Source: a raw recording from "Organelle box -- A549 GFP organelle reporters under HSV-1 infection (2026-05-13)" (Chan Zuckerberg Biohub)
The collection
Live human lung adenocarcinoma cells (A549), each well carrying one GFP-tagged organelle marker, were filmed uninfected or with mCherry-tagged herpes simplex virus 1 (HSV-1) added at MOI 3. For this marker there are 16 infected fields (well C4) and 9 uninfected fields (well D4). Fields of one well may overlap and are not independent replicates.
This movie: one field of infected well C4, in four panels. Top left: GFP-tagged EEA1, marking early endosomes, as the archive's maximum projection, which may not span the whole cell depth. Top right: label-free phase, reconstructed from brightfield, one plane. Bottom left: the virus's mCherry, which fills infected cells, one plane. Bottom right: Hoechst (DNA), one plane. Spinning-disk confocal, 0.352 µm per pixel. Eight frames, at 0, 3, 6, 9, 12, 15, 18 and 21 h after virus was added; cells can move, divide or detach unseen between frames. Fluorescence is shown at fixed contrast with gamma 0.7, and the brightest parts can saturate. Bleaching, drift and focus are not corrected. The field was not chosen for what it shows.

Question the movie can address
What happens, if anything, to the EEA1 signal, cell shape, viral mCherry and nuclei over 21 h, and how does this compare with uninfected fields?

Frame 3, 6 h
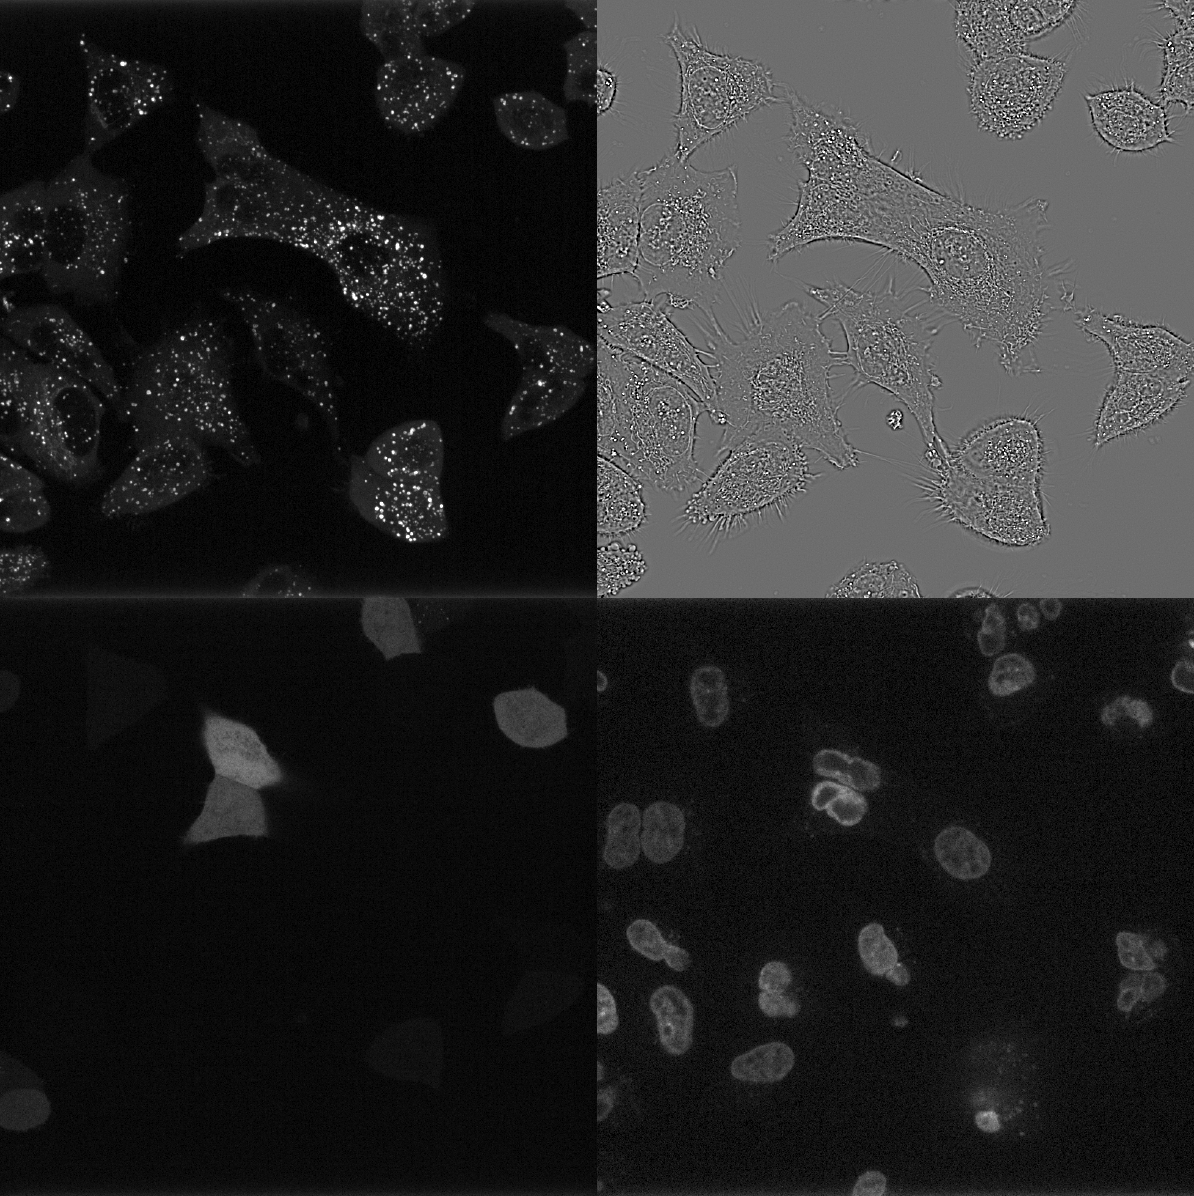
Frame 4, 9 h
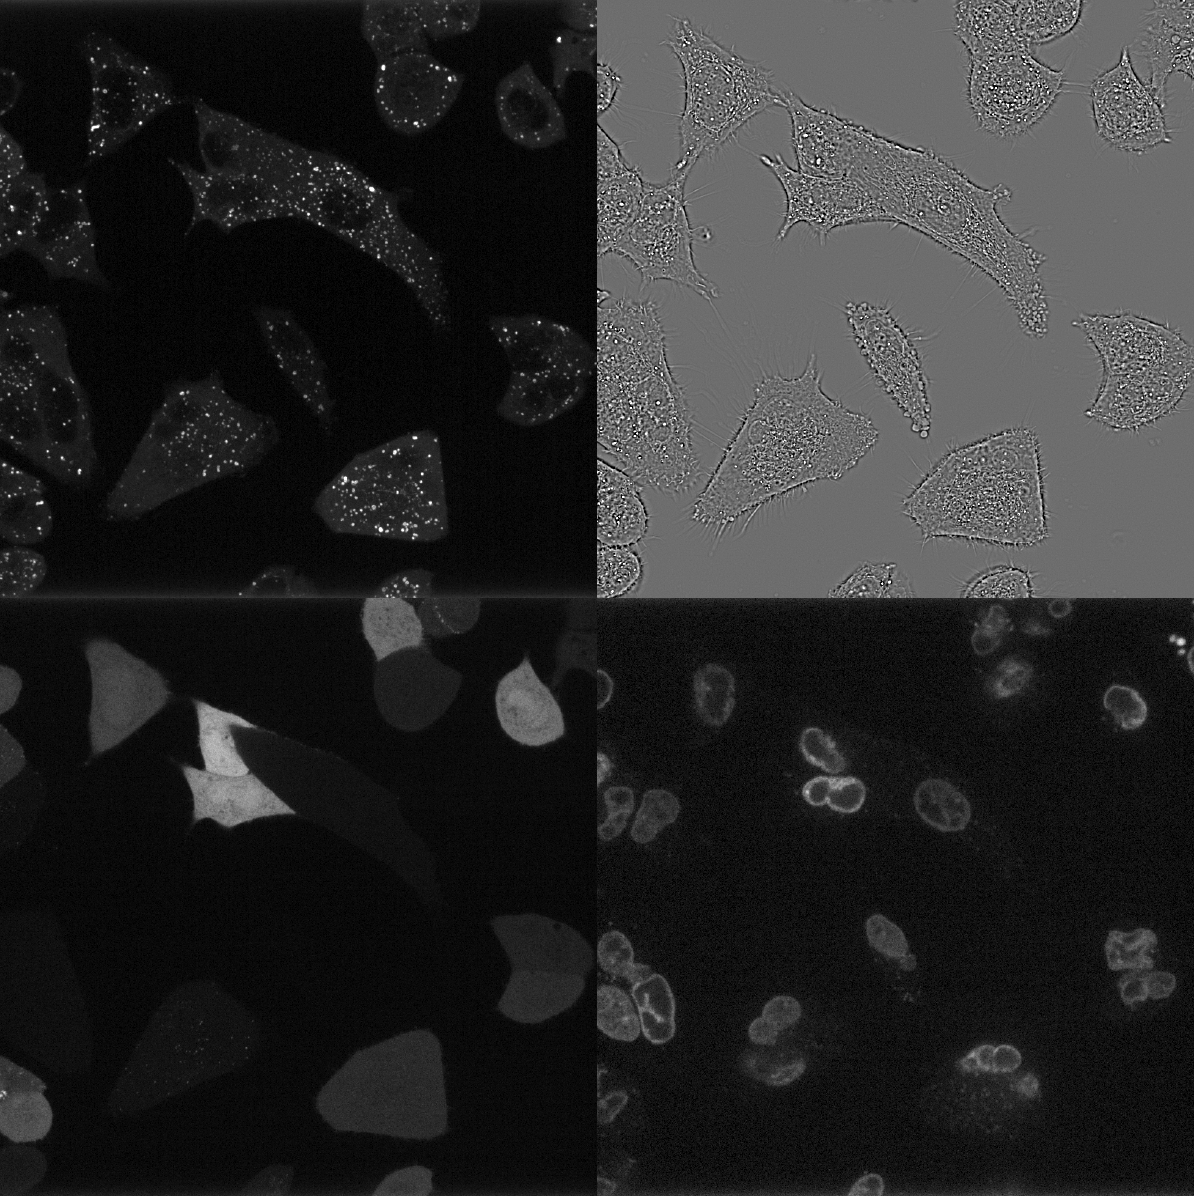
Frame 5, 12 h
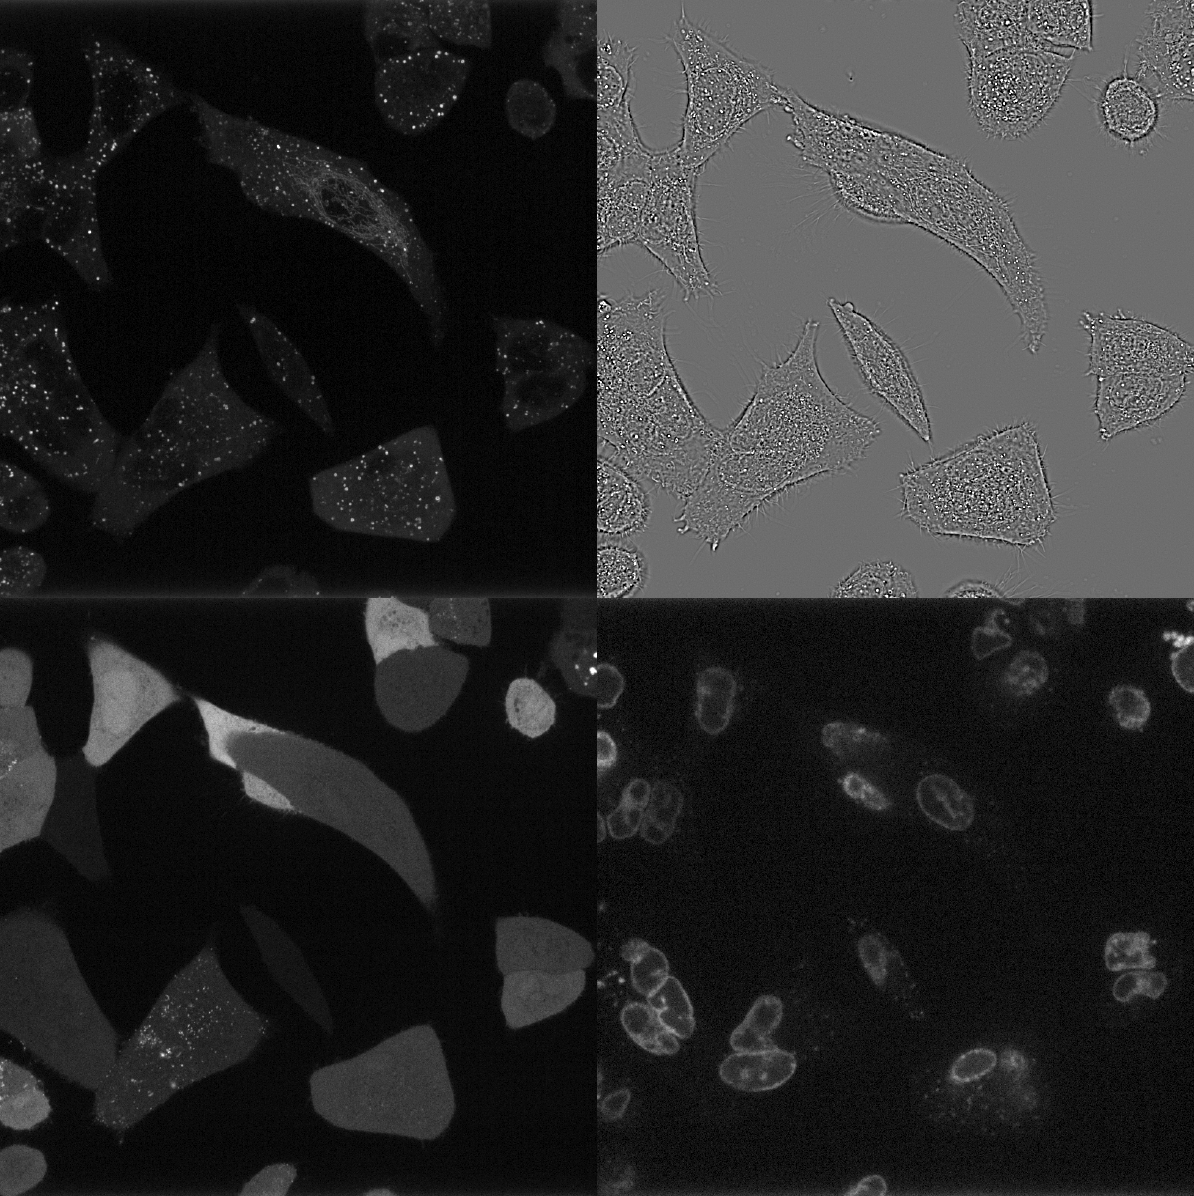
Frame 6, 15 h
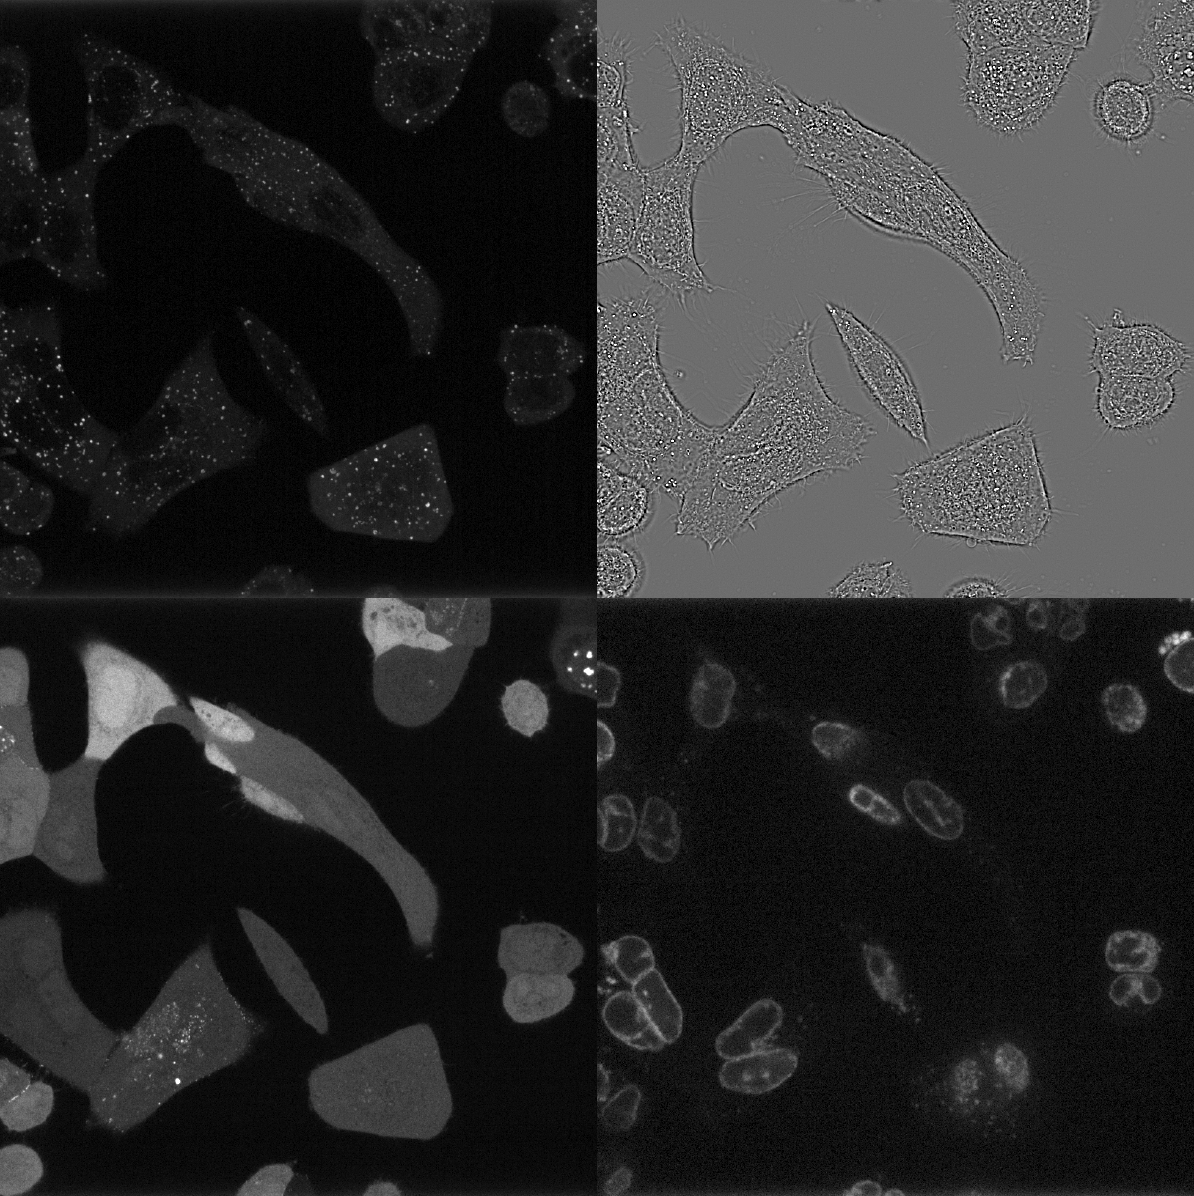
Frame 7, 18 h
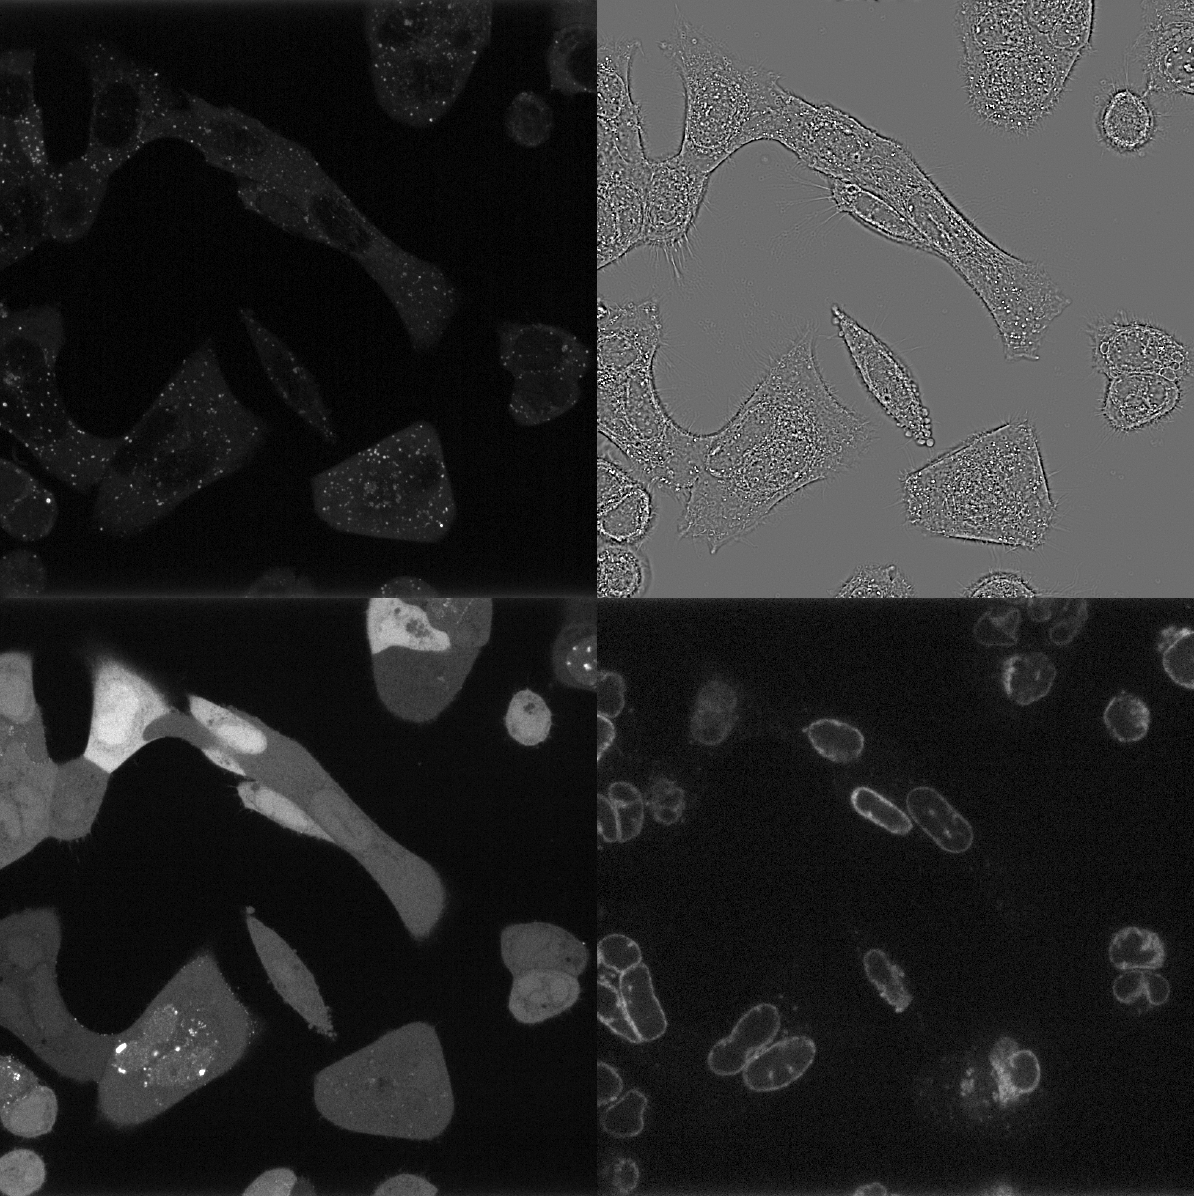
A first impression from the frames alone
EEA1 briefly forms looping filaments, then the network is gone. Seen: at 12 h EEA1 runs in fine filaments around the nucleus and along the cell, as its mCherry is rising clearly. At 9 h the cell had small puncta, and at 15 h scattered puncta over haze. Known: EEA1 normally marks round early endosomes, and HSV-1 ICP0 can bundle and then disperse microtubules (PMC2882321). Inference: EEA1 may coat tubulated endosomes when fission fails, or gather on cytoskeletal bundles, in a short window between endosome dimming and final loss. The notes record a similar 12 h network in another infected field. Bleaching cannot create a network.

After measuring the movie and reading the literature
Endosome tag briefly lights a thread-like cell network
In one herpes-infected lung cell, the tag that normally marks round early endosomes also appeared as a dense web of fine threads around the nucleus in a single three-hourly image and then was gone, with fainter threads at six other sites; what the threads are, and whether the virus causes them, is untested.

First, the limits: no test here identifies the threads or shows that the virus causes them. No organelle or cytoskeletal marker, untagged cell or raw stack is available.

What is seen is striking but rare. EEA1 normally sits on round early endosomes. In one long cell it does so at 9 h; at 12 h GFP also forms a dense looping web around and over the nucleus; by 15 h only puncta and haze remain. The largest linked ridge component is 940 px, against at most 219 px in every other frame examined. That is 1 of 32 infected frames and 0 of 16 uninfected, too few to show dependence on infection. By unblinded eye I also found a ring in C_4_9 and five fainter sites in three of the four infected fields, none in C_4_5. The detector misses all six, and crowded puncta could hide such threads in the two uninfected fields.

Timing against viral mCherry is loose. The web appears on the steep rise, 14 to 100 units between 9 and 12 h, but thread-frame values run from 9.8, not clearly positive, to 263 over six sites.

Could the projection make it? It can merge threads from different depths and lay them over the nucleus, and moving puncta might draw trails. A continuous web among sharp puncta is unlikely to arise so, but faint cases could be aligned puncta. Other channels show no web.

What are the threads? In the web cell GFP matches phase texture (z=5.9) and tends to avoid mCherry (z=-2.2), neither being so at 9 h; the ring is similar (z=3.1, -2.7). This hints at a tubular organelle such as mitochondria, which branch in HSV-1 infection. The count is against a firm claim: beyond all shifted copies, phase match holds in 2 of 7 sites, mCherry exclusion in 1, both in none. The mCherry signal persists at 15 h without a web, and phase and mCherry barely anticorrelate. GFP totals are also mixed. I put organelle coating at about 35%, with endosomal tubules, bundled cytoskeleton and autofluorescence open.

The nearest work opened, PMC7948757, describes EEA1 vesicles gathering near the nucleus and dispersing, with no threads in the passages read; its EEA1 supplement was not seen. What remains new is the transient web itself. The dataset has no paper.

Next: blinded scoring of all 25 fields, minute-scale imaging with mitochondrial, ER, tubulin and transferrin-receptor markers, infected untagged cells and anti-EEA1 staining.

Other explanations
1. EEA1-positive endosomal tubules (about 28%). For: EEA1 is already on endosomes, and transferrin-receptor tubules occur in HSV-1-infected CHMP4C-depleted cells (PMC8262985). Against: those need depletion and another marker; round puncta coexist with the web.
2. EEA1 on microtubule or intermediate-filament bundles (about 22%). For: ICP0 bundles, then disperses, perinuclear microtubules (PMC2882321), with similar brief arrays; four of seven sites lack both clear phase match and mCherry exclusion, or show only one. Against: phase match in the web cell, weakly.
3. Mitochondrial flavin autofluorescence in the GFP channel (about 10%). It would give a mitochondrial pattern; no untagged cells exist here to exclude it.
4. Projection, bleed-through, cell mix-up or display (under 5% for the full web). Projection can make threads at different depths look joined and lie them over the nucleus, and puncta moving during the stack could draw trails; a dense continuous web among sharp round puncta is hard to make this way, but raw stacks were not seen. Gamma and gain can make faint threads more visible, not create them. Faint cases could be aligned puncta. mCherry and Hoechst show no web; the same cell has EEA1 puncta before and after.
5. The threads are unrelated to infection (separate from their identity): not excluded, since 1 of 32 against 0 of 16 frames cannot show virus dependence.

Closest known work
Nearest: PMC7948757 (opened). HSV-1 timestamp virus; EEA1 and Rab4a vesicles gather beside the nucleus then disperse, mitochondria become networked, microtubules bundle. Same: staged endosome remodelling. Left as new: EEA1 signal in a transient thread web, seen fully in one cell. Its supplementary Fig. S3B (EEA1) was not visible to me and could show it.
PMC8262985 (opened): transferrin-receptor tubules in about 25% of infected CHMP4C-depleted cells; different marker, needs depletion.
PMC2882321 (opened): ICP0 linear perinuclear arrays and microtubule dismantling; not EEA1.
PMC9262197 (opened): mitochondria elongate and branch in infected cells; no EEA1 in the passages read.
PMC5847334 (opened): Rab5 moves to mitochondria under oxidative stress; no virus, EEA1 rises in cytosol.
PMC8946653 (abstract only): PI3P loss releases FYVE-domain proteins, a possible release route.

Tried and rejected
A Hessian ridge count was dominated by image borders; an oriented line filter chained crowded puncta in uninfected cells; one run crashed. Total masked ridge length was higher in uninfected than infected fields. Linked-component size isolates only the full web and misses the six other sites, so it cannot show that faint threads are absent from controls. The ring at 15 h had too few pixels to test. Two candidate sites were dropped as unconvincing (main top cell 15 h, C_4_3 lower-left 15 h). Cell-level frequency and alignment to mCherry onset were not measured; twelve infected and seven uninfected fields of the set were not examined. No further measurement was run at revision because the call budget was nearly spent.

